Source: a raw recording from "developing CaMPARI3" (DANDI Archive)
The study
CaMPARI is a fluorescent calcium sensor that violet light converts permanently from green to red while calcium is high. It also dims reversibly on binding calcium, so it can follow activity in real time, with the opposite sign to GCaMP. To develop CaMPARI3, the authors expressed CaMPARI1 and candidate variants in mice with viral vectors and compared them by two-photon imaging of the living visual cortex.

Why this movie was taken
It is one of many recordings made to compare variants. A living mouse (P60) expresses CaMPARI1 variant 8 from a PHP.N-capsid virus injected retro-orbitally. It was imaged at 950 nm, about 115 µm deep, during visual stimulation of unstored type and timing. Left: fluorescence (darker when calcium rises). Right: the same area, showing the fall below each pixel's 85th percentile in noise units, 1 (black) to 10 (white). The clip covers 0 to 59.6 s in 150 frames, 0.4 s apart, each averaging 12 raw frames, with smoothing in time and space. It is a 172 × 172 px crop of a 512 × 512 field, enlarged 2-fold; scale unknown. Crop and excerpt were placed using the authors' traces, so are not a random sample. No motion or bleaching was corrected; noise, movement, bleaching, stray light or vessel shadows can also appear on the right.

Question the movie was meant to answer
Does the sensor's fluorescence change in this field during the recording, and if so where, when and how?

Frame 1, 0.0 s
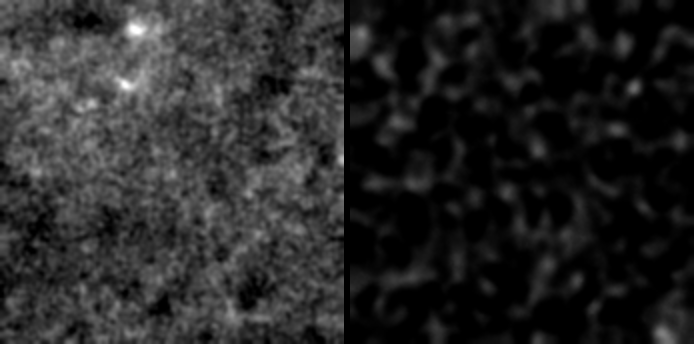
This is living mouse visual cortex about 115 µm down, probably near the layer 1 to layer 2/3 border, where dendrites and axons form dense neuropil among neuronal cell bodies, glia and capillaries. The virus crossed from the blood to deliver the CaMPARI1 variant. When a neuron fires, or its dendrites receive strong input, calcium enters through voltage-gated channels and synaptic receptors. Calcium-bound calmodulin in the sensor then grips its partner peptide and dims the fluorophore. Pumps and exchangers clear the calcium, and fluorescence recovers as the sensor lets go; purified CaMPARI1 releases calcium slowly, at about 0.3 per second (PMC6202339), so recovery may take seconds, though this variant may differ. The experiment asks whether visual input drives such dimming in single cells, local neuropil or the whole field.

The tissue does not start at its brightest: the dimming map is already speckled over the whole field. Calcium may be raised in fine dendrites and axons, or less light may be reaching the detector; the reduced time smoothing at a clip's start makes the speckle coarser but does not lower the mean. Fluorescence is diffuse and mottled, as expected from unresolved neuropil, with no clear cell outlines. Two compact bright spots may be strongly expressing cell parts or autofluorescent granules; brightness alone does not mean activity. The small dark areas could be vessels or weakly labelled cell bodies. I see no single cell or patch that stands out as active.

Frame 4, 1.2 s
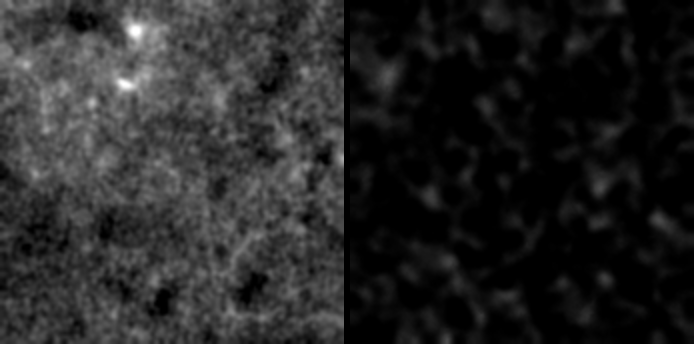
The neuropil stays dim as a whole over these 1.2 s, gaining only about 0.2% in fluorescence, so whatever lowered it at the start has not yet ended. Raised calcium in many fine dendrites and axons, or reduced light collection, would both look like this. No single cell or patch of neuropil shows a convincing response. Faint dimming patches shift from frame to frame, and the two edge patches from the start have faded; they trace no cell body or process, so noise explains them better. Much of the apparent quieting of the map comes from the time smoothing, which has fewer neighbouring frames at the start of a clip.

The lasting structure is now easier to separate from activity. The compact dark areas hold their place and shape while the map stays nearly black over them, so they are probably vessels in cross-section or cell bodies or nuclei with little sensor, not neurons dimmed by calcium. A thin, curved, brighter line beside one of them is probably a dendrite or axon filled with sensor. The two bright spots also persist, which fits strong expression or autofluorescence.

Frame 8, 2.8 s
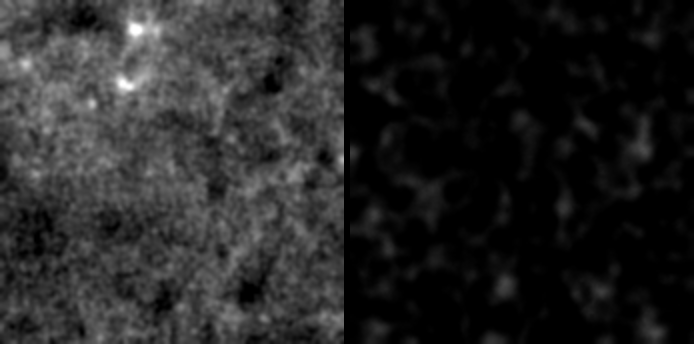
The neuropil as a whole begins to brighten after 1.6 s, so the low state it started in is ending; calcium clearance from many fine processes, or recovering light collection, could do this. No cell responds on its own. One small neuropil patch dims weakly from 1.2 to 2.4 s, strongest near 1.6-2.0 s, and is gone by 2.8 s. A local dendritic calcium rise could last that long, but so could noise spread by the time smoothing, and the patch is no stronger than others that come and go.

The anatomy becomes easier to read as the noise settles. A faint rim joins the two bright spots around a darker centre, so they may belong to one cell, with sensor in its cytoplasm and little in its nucleus, rather than being separate granules. Thin processes and the edges of dark areas look sharper or weaker from view to view, but these differences are within photon noise and the tissue does not shift measurably. They therefore indicate neither a change in depth nor calcium entry.

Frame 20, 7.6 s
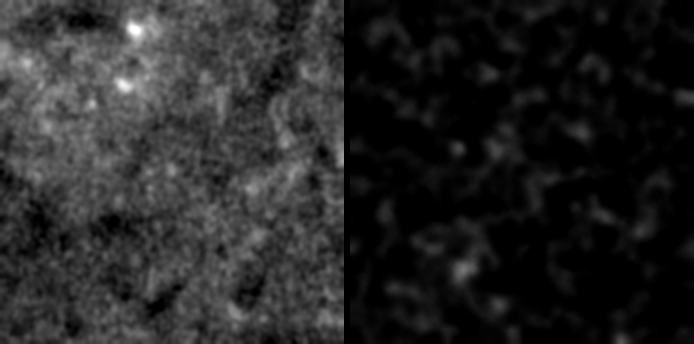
The neuropil completes a field-wide recovery and then dims together. Fluorescence climbs about 0.9% from 2.8 s to its highest level so far near 4.8 s, with the dimming map almost empty at 4.4-6.0 s, so calcium is probably near baseline then. Between 6.4 and 7.6 s it falls by about 1% almost everywhere, in roughly a second. Shared synaptic input could raise calcium in many unresolved dendrites and axons at once; in other mouse visual cortex, neuropil responds to gratings reliably and coherently over at least 200 µm (PMC5519560). A change in collected light could also lower the whole field. I count this as the first dip to begin within the recording.

One neuropil patch grows from 6.0 to 7.6 s, making it the strongest local candidate. It outlines no cell, and equally strong random brightenings occur, so it may be noise summed with the wider dip.

The rim between the bright spots and the dark areas keep their places; the small differences in their outlines are within noise. Tissue movement therefore does not explain the dip.

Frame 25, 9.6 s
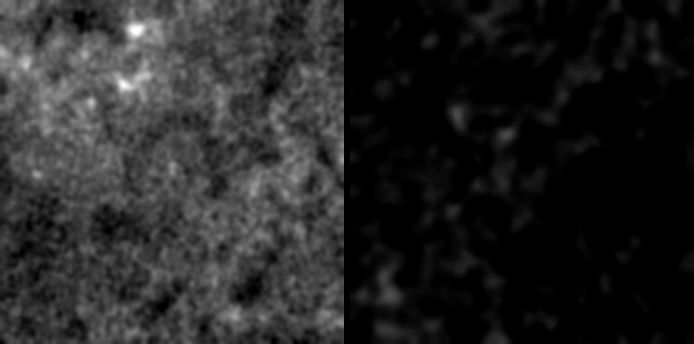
The neuropil recovers its fluorescence over about 2 s after the first dip, though not evenly. The side away from the paired bright spots overshoots, ending about 0.8% above the rest of the field and almost empty of dimming by 8.8-9.6 s, while faint patches persist on their side and in the middle. Calcium clearing at different rates in different neuropil could do this, as could uneven changes in collected light.

The candidate neuropil patch fades steadily after 7.6 s and is nearly gone by 9.6 s. Its slow rise and fall could reflect a small local calcium signal, though it never outlined a cell or process. Another weak patch appears nearby from about 8.8 s, so such patches are not rare.

The rim around the dark centre between the bright spots is readable again at 8.4-9.2 s, supporting a single cell with a sensor-poor nucleus. Its clarity varies only as much as noise allows, so it reports neither movement nor firing.

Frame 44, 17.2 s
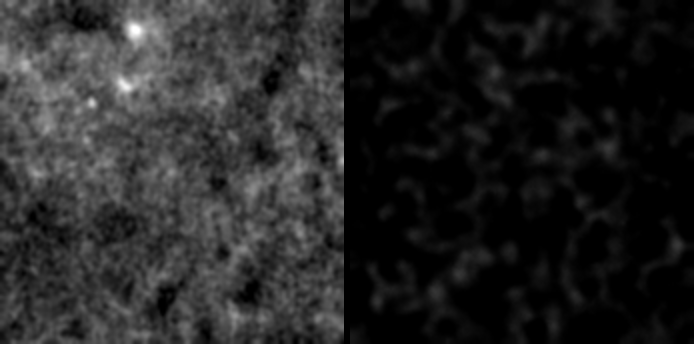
The neuropil returns to baseline by about 11 s, holds there until 14.8 s, then dims almost everywhere by 16.0 s and stays low to 17.2 s. This second dip, about 0.9% deep, begins roughly 8 s after the first and falls as quickly. Shared input, visual or from a change in arousal, could raise calcium in many fine dendrites and axons at once. The dimming forms a broken mesh rather than outlining cells, as photon noise does when the whole field darkens slightly. Reduced light collection is possible too, and two dips alone cannot establish a rhythm.

No single cell responds convincingly. Weak neuropil patches at 10.8-12.0 s and a brighter spot at 16.0 s fade by the next views. The presumed cell between the paired spots and the vessel-like dark areas hold their positions, so a change in depth is unlikely to have caused the dip.

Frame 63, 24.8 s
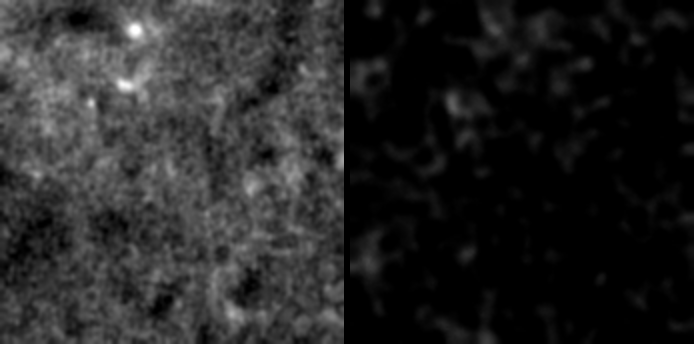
The second widespread dip ends abruptly: neuropil fluorescence is still low at 18.4 s but back near its highest level by 19.6 s, and it stays high through 22.8 s. Recovery in about a second is close to the fastest that the time smoothing can show. Purified CaMPARI1 lets calcium go several times more slowly (PMC6202339), so either this variant is quicker in the living brain or part of the change is not calcium.

From 23.2 s a third, shallower dip begins, again about 8 s after the previous onset. It falls mainly on the side of the paired bright spots, while much of the opposite side stays almost blank. Different inputs could drive different neuropil, or collected light could change unevenly. The strongest patch, beside the lower spot at 24.8 s, is a candidate for local calcium entry, but it outlines no cell and is matched by brightenings of the same size elsewhere.

The rim, vessel-like areas and thin processes remain in place, so a shift in tissue depth is not needed to explain either change.

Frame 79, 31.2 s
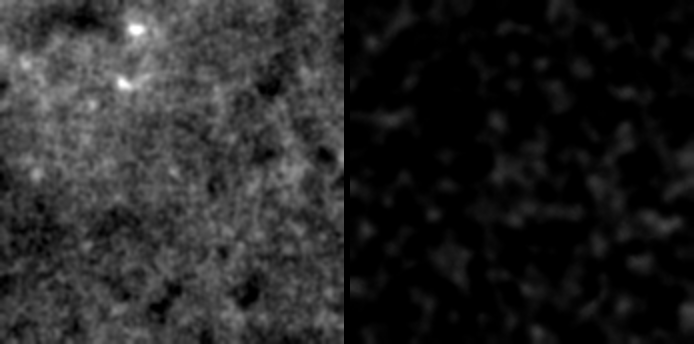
The third, shallow dip lingers in the neuropil until about 27 s, eases partly, and gives way to another widespread loss from 30.8 s. The patch beside the lower bright spot is gone by 26.0 s, so the candidate for local calcium entry did not develop. Another weak patch, at the edge of a broad dark area, is present from 24.8 to 26.8 s and gone by 28.0 s. Calcium clearance from a few dendrites could take that long, but the patch follows no cell or process.

Dimming is sparse everywhere from 28.0 to 30.0 s, though the field does not regain its earlier peak. At 31.2 s dimming reappears mainly in the middle and on the side away from the paired spots, the reverse of 24.8 s. Different inputs could activate different neuropil, and uneven light collection could also do it. The vessel-like areas and thin processes keep their outlines within noise, so a tilt of the tissue is not supported. The partial rim between the paired spots shows no distinct dimming, so that presumed cell gives no sign of firing.

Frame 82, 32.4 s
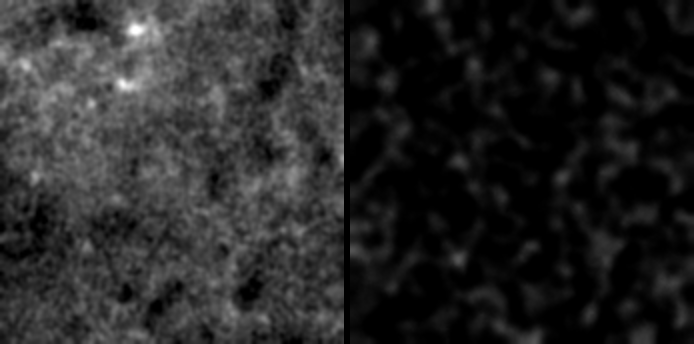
The neuropil loses sensor fluorescence across the whole field, a fourth widespread dip and the deepest since the start of the recording. It falls about 0.9% within a second, between 30.8 and 31.6 s, and stays low at 32.4 s, including on the side of the paired bright spots. The four dips began near 7, 15.4, 23.4 and 30.9 s, about 8 s apart. A repeating visual stimulus could drive such a rhythm; in other CaMPARI recordings of mouse visual cortex, gratings were shown for 4 s and followed by 4 or 8 s of gray (PMC9871923). Shared input to many fine dendrites and axons therefore becomes more plausible, although stimulus-linked changes in blood or stray screen light would follow the same rhythm.

No cell body or process is outlined, and one brighter neuropil patch on the far side keeps its fluorescence. The most distinct spot of dimming sharpens from 31.6 to 32.0 s and persists at 32.4 s; a brief local calcium rise is possible, but noise on top of the wider dip would look the same.

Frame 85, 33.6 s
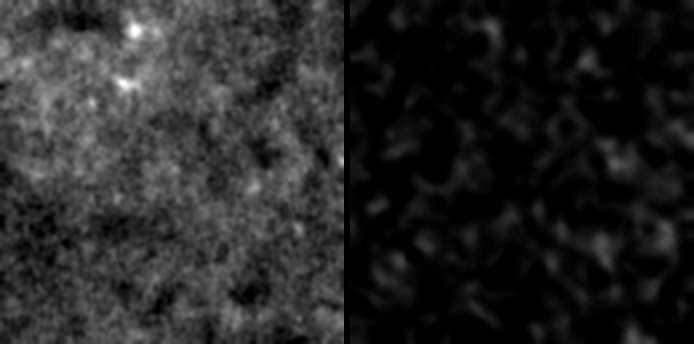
The fourth dip in sensor fluorescence eases slightly near 33.2 s but does not end: neuropil across the field is still about 0.8% below the level before the dip. The dimming thins in places by 32.8 s and then becomes patchier, mainly on the side away from the paired bright spots. Calcium held up by continuing shared input could keep it low, as could a lasting fall in collected light. The distinct spot from 32.4 s is gone by 33.2 s, so it was not a lasting calcium signal.

Three neuropil patches on the far side persist or strengthen. One concentrates at 32.8-33.2 s and begins to spread and weaken by 33.6 s, a time course that fits local calcium entry and clearance in fine dendrites or axons, though time smoothing also prolongs noise. The second overlies a dark, vessel-like area and the third surrounds a small bright structure. None matches a cell body, and the underlying structures do not move measurably, so noise within the wider dip is the simplest explanation for all three.

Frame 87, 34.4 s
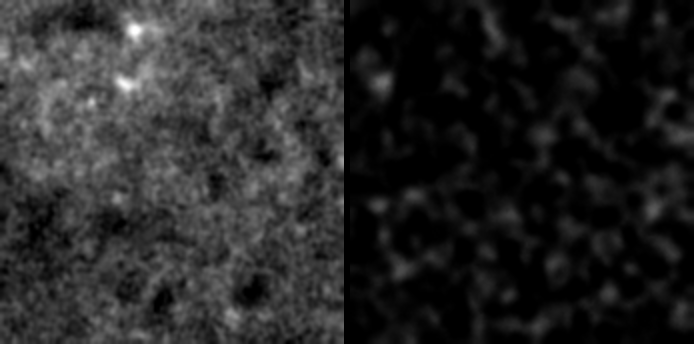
The fourth dip deepens again: by 34.4 s neuropil fluorescence across the field is almost as low as at 32.0 s, so the widespread state has lasted more than 3 s. Sustained input to many fine dendrites and axons could hold calcium up this long, as could a lasting fall in collected light.

The local patches do not share that persistence. The candidate for local calcium entry on the far side loses its core and spreads into a faint broken ring, and the patches over the vessel-like area and around the small bright structure disappear or fragment within 0.8 s. Such rapid turnover fits noise riding on the wider dip better than calcium in fixed processes.

On the side of the paired bright spots, a new compact patch appears at 34.0 s and is the map's strongest by 34.4 s. Local dendritic calcium entry is possible, but it outlines no cell, and earlier patches like it soon faded. The presumed cell between the spots shows no distinct dimming of its own, and the dark areas hold their shape within noise.

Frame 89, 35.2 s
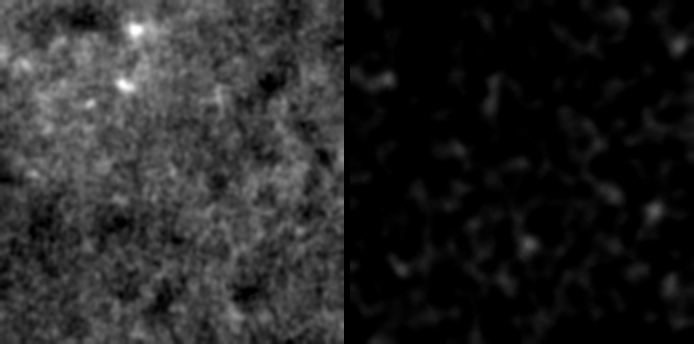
The neuropil returns toward its calcium baseline in one quick step: most of the fourth dip is reversed between 34.4 and 35.2 s, after about 4 s in the low state. The mesh of dimming thins across most of the field, leaving a few compact spots. Calcium clearance could do this only if the sensor releases calcium quickly, since the change is close to the fastest that the time smoothing can show; a stepwise change in collected light would look similar. A low state of about 4 s is also what a 4-s stimulus would give.

The most persistent spot is on the far side, at the edge of what is probably the faint broken ring from 34.4 s. It peaks near 34.8 s and is still distinct at 35.2 s while its surroundings recover. Calcium lingering in a few processes is possible, but it outlines no cell or process. A second spot, nearer the middle, has only just formed. The patch on the side of the paired bright spots weakens and stretches out, so it too did not build.

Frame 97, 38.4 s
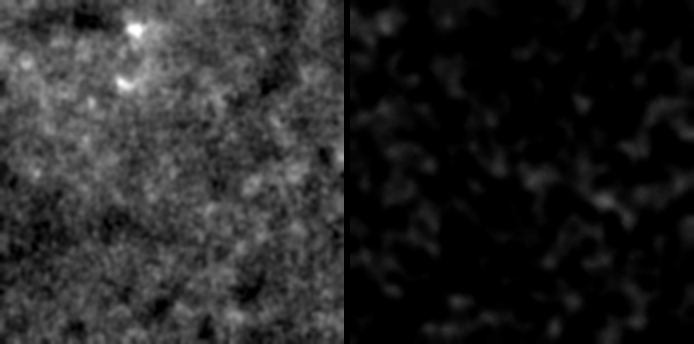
The neuropil completes its return to near-baseline calcium, then a fifth weak, widespread dip in sensor fluorescence begins. The two compact spots from 35.2 s remain at 35.6 s but are gone by 36.4 s, so neither became a sustained calcium signal. Dimming is sparse through 37.2 s, then spreads over both sides of the field by 38.0-38.4 s as fluorescence falls about 0.7%, leaving some areas blank. The onset is again 7-8 s after the last, which fits repeated shared input better than random events, but no cell body is outlined.

The strongest new patch, on the far side, grows from a faint spot at 36.8 s and gains a short tail by 38.4 s. Calcium entering a few fine processes could do this, and a small bright structure lies right beside it, but noise on the falling background could draw the same shape.

The vessel-like dark areas and thin processes keep their places within noise, so movement does not explain the dip. The partial rim between the paired spots shows no distinct dimming.

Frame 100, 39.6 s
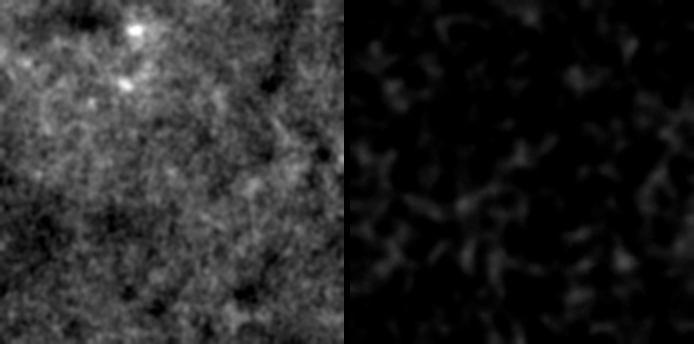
The fifth widespread dip holds at a steady level: over 1.2 s neuropil fluorescence stays about 0.7% below its last peak, while the visible patches of dimming move to different places. Input that continues to reach many fine dendrites and axons could keep the average low, as could reduced collected light. The strongest far-side patch loses its core by 38.8 s and is almost gone by 39.6 s, so any calcium entry there was brief; the small bright structure beside it remains visible. Meanwhile a faint mesh forms from the middle toward the broad dark area, and a compact far-side spot emerges from diffuse dimming between 39.2 and 39.6 s. Different dendrites and axons could be taking over, but neither change follows a cell or process, and smoothed noise would also drift this way.

At 39.6 s a faint arc of dimming borders the upper bright spot, but the presumed cell itself does not dim more than the rest of the field and its outline is steady. Noise explains the arc better than firing.

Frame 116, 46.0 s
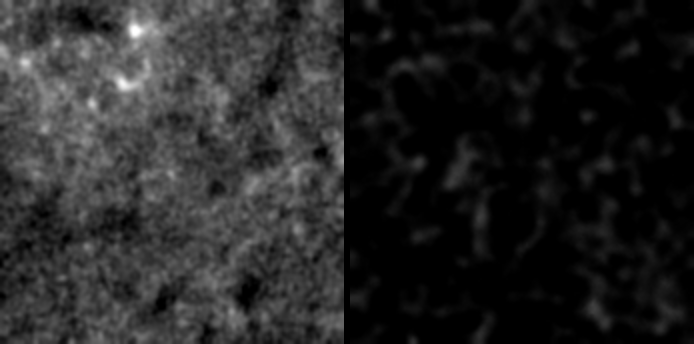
The fifth dip lasts longer than any before it: neuropil fluorescence stays low until about 42.8 s, returns near baseline only around 44 s, and is slipping down again by 46.0 s. Some 5 s in the low state could mean prolonged shared input to fine dendrites and axons, or a slower change in blood or collected light added to it.

No local event matches that duration. A compact patch in the middle, distinct at 41.6 s, is gone by 42.8 s, and two small spots nearby at 44.0 s are lost by 44.8 s. Brief calcium entry into a few fine processes could look like this, but so could smoothed noise. A broken ring of dimming gathers at 44.0-44.8 s, tempting to read as cytoplasm around a nucleus, yet elongated patches have replaced it by 46.0 s. A firing cell should keep its outline, so noise fits better.

By 46.0 s a curved rim is clear beside the lower bright spot around the dark centre, supporting sensor-filled cytoplasm around a sensor-poor nucleus. It does not dim, so the presumed cell again gives no sign of firing.

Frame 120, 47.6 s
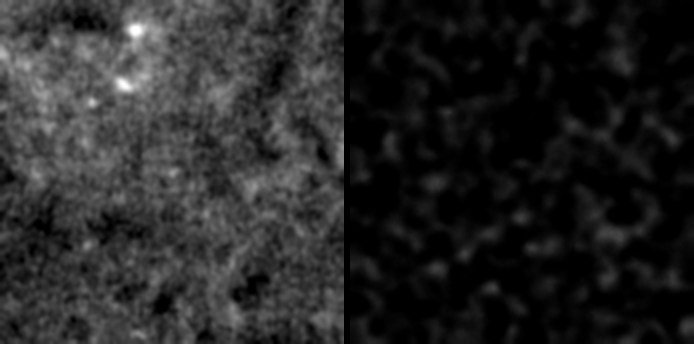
The neuropil slides further into a sixth widespread dip. Fluorescence has been falling gradually since about 45 s, is already below baseline at 46.0-46.4 s, and drops faster by 47.2-47.6 s, with scattered patches of dimming on both sides of the field and none outlining a cell. Weak shared input to many fine dendrites and axons remains possible, as does a loss of collected light; the gradual start differs from the step-like earlier onsets.

One middle neuropil patch strengthens at 46.4 s and breaks up by 46.8 s, too brief to separate local calcium entry from noise. Far-side dimming gathers into a half-ring by 47.6 s, but its shape changes at each step and no matching cell is visible there, so it is weak evidence for a firing neuron.

The curved rim beside the lower bright spot looks fainter, but by no more than noise, and it leaves almost no dimming signal while both spots stay bright. That gives no support for calcium entry into the presumed cell.

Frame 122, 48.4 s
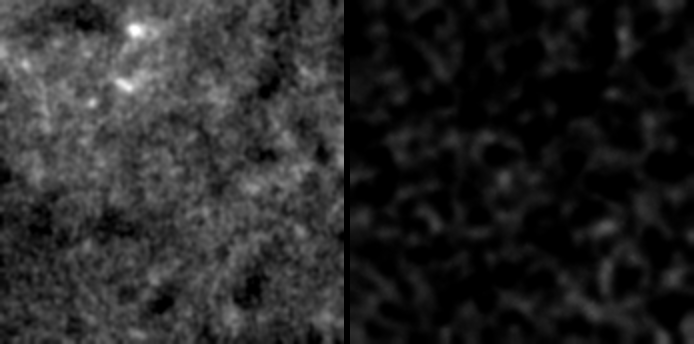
The sixth dip reaches the lowest sensor fluorescence of the recording so far, about 1.1% below its level at 44 s. The loss is spread over the whole neuropil, as expected if many fine dendrites and axons share input or if less light is collected, while the visible patches keep changing place. The far-side half-ring shrinks to a small arch with a tail by 48.0 s, then splits into a compact patch and a short strip by 48.4 s. A firing neuron's cytoplasm would dim in a stable shape, so this argues further against that reading. Other partial rings form elsewhere in the map by 48.4 s, as expected when photon noise makes a mesh over a uniformly darker field.

The compact patch could be brief calcium entry into fine processes, but it has no matching structure. The strip overlaps a vessel-like dark area that holds its shape within noise, so it is not evidence of movement. The presumed cell between the spots does not dim more than its surroundings.

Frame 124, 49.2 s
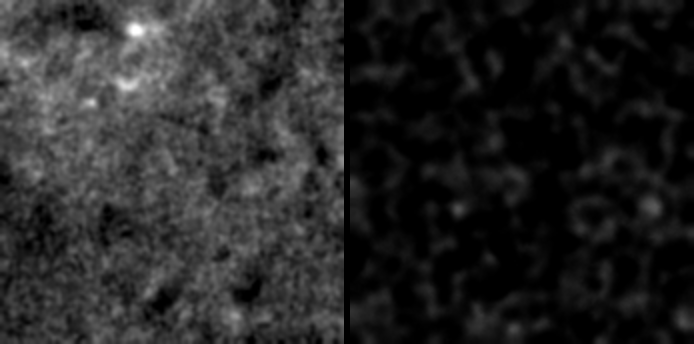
The neuropil begins to climb out of the sixth dip, slowly: fluorescence gains only about 0.2% by 49.2 s and dimming still covers most of the field. A gradual rise could reflect calcium leaving many fine dendrites and axons, or light collection recovering. The compact far-side patch opens into a ring by 48.8 s, which weakens and tightens by 49.2 s around roughly the same centre. Calcium in the cytoplasm around a nucleus would look like this, but no matching cell is visible there and the rim changes within 0.4 s, so smoothed noise remains more likely. The neighbouring strip fades.

A compact spot beside the ring strengthens at each step and becomes the map's strongest. Local calcium entry into fine processes is possible, but it outlines no cell and rises from a field that is already dim.

The curved rim at the lower spot is readable again. Two faint streaks of dimming now flank the presumed cell's dark centre, but they are no stronger than others, so they are weak evidence for firing.

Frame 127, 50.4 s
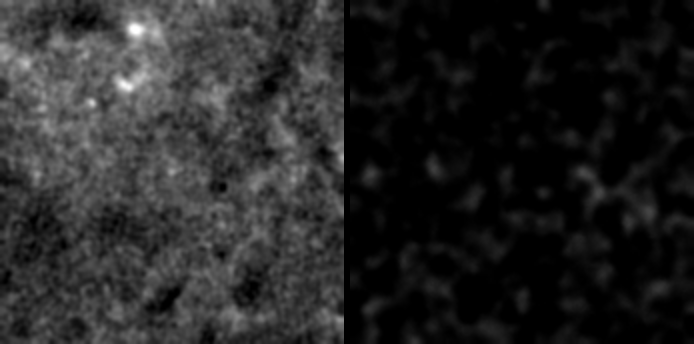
The sixth dip fades gradually without a responding cell. The neuropil recovers fluorescence over much of the field, most clearly around the paired bright spots and toward the middle, but is still about 0.6% below its level at 44 s by 50.4 s, with dimming left mainly as far-side fragments. This rise, spread over 2 s, is slower than the step-like ends of the second and fourth dips and fits slow calcium unbinding or clearance better than those did, though a slow change in blood or light collection would do as well.

The far-side ring breaks up by 49.6 s, which argues against a firing cell body. The compact spot beside it weakens and merges into an arc by 50.0 s, so any calcium entry there was brief. By 50.4 s the fragments form a branched figure that resembles a dendrite, but no matching process is visible and its parts were arranged differently 0.4 s earlier, so smoothed noise fits better.

The streaks flanking the presumed cell's dark centre disappear, removing that hint of firing.

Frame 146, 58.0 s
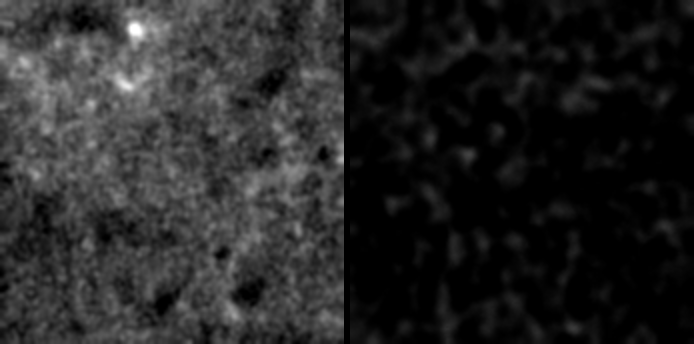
The neuropil completes its recovery to near-baseline calcium by 53.2 s, then dims across the field in a seventh widespread dip. Dimming is almost absent at 52.8 s, so any calcium raised in the sixth dip had cleared. Fluorescence then falls about 1.2%, fastest between 54.8 and 56.0 s, first near the field's edges and then as a faint broken mesh that is easing slightly by 58.0 s. The dips now recur on average every 8 s. Such a steady rhythm favours repeated visual input to many fine dendrites and axons, or stimulus-linked blood or light changes, over random events, but their true timing against the stimulus is unknown.

The branched far-side figure leaves only a compact spot at 51.6 s, gone by 52.8 s. Other branch-like strips at 54.4 and 55.6 s follow different paths with no matching process, so they probably reflect smoothed noise rather than a firing dendrite.

The rim between the paired spots is most complete at 54.4 s and shows no distinct dimming. The vessel-like areas stay in place, so tissue movement does not explain the rhythm.

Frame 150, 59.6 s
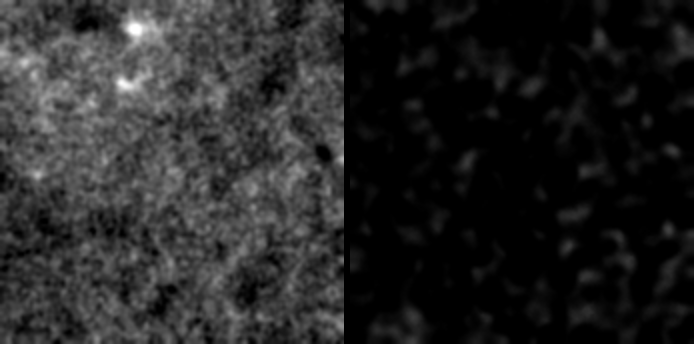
The seventh dip ends as the clip does: neuropil fluorescence rises about 0.5% from 58.4 s, and the broken mesh breaks into shifting patches. One middle patch gathers by 58.8 s and becomes compact by 59.2 s; another, farther from the paired bright spots, peaks at 59.2 s and weakens by 59.6 s. Brief calcium entry into fine processes is possible, but neither follows a cell or process. The grainier last view probably reflects less time smoothing at the clip's end, so its new fragments are weak evidence, as is the apparent darkening of a vessel-like area at the far edge.

The rim at the lower bright spot forms a cup without clear dimming, so the presumed cell ends as quiet as it began.

Over the minute, the sensor shows field-wide dips of about 1-2% that recur every 8 s or so, and no convincing firing cell. The rhythm fits repeated visual stimulation acting on the neuropil, but blood or stray screen light could follow the same schedule, and sparse or fast activity in single cells could lie below detection.

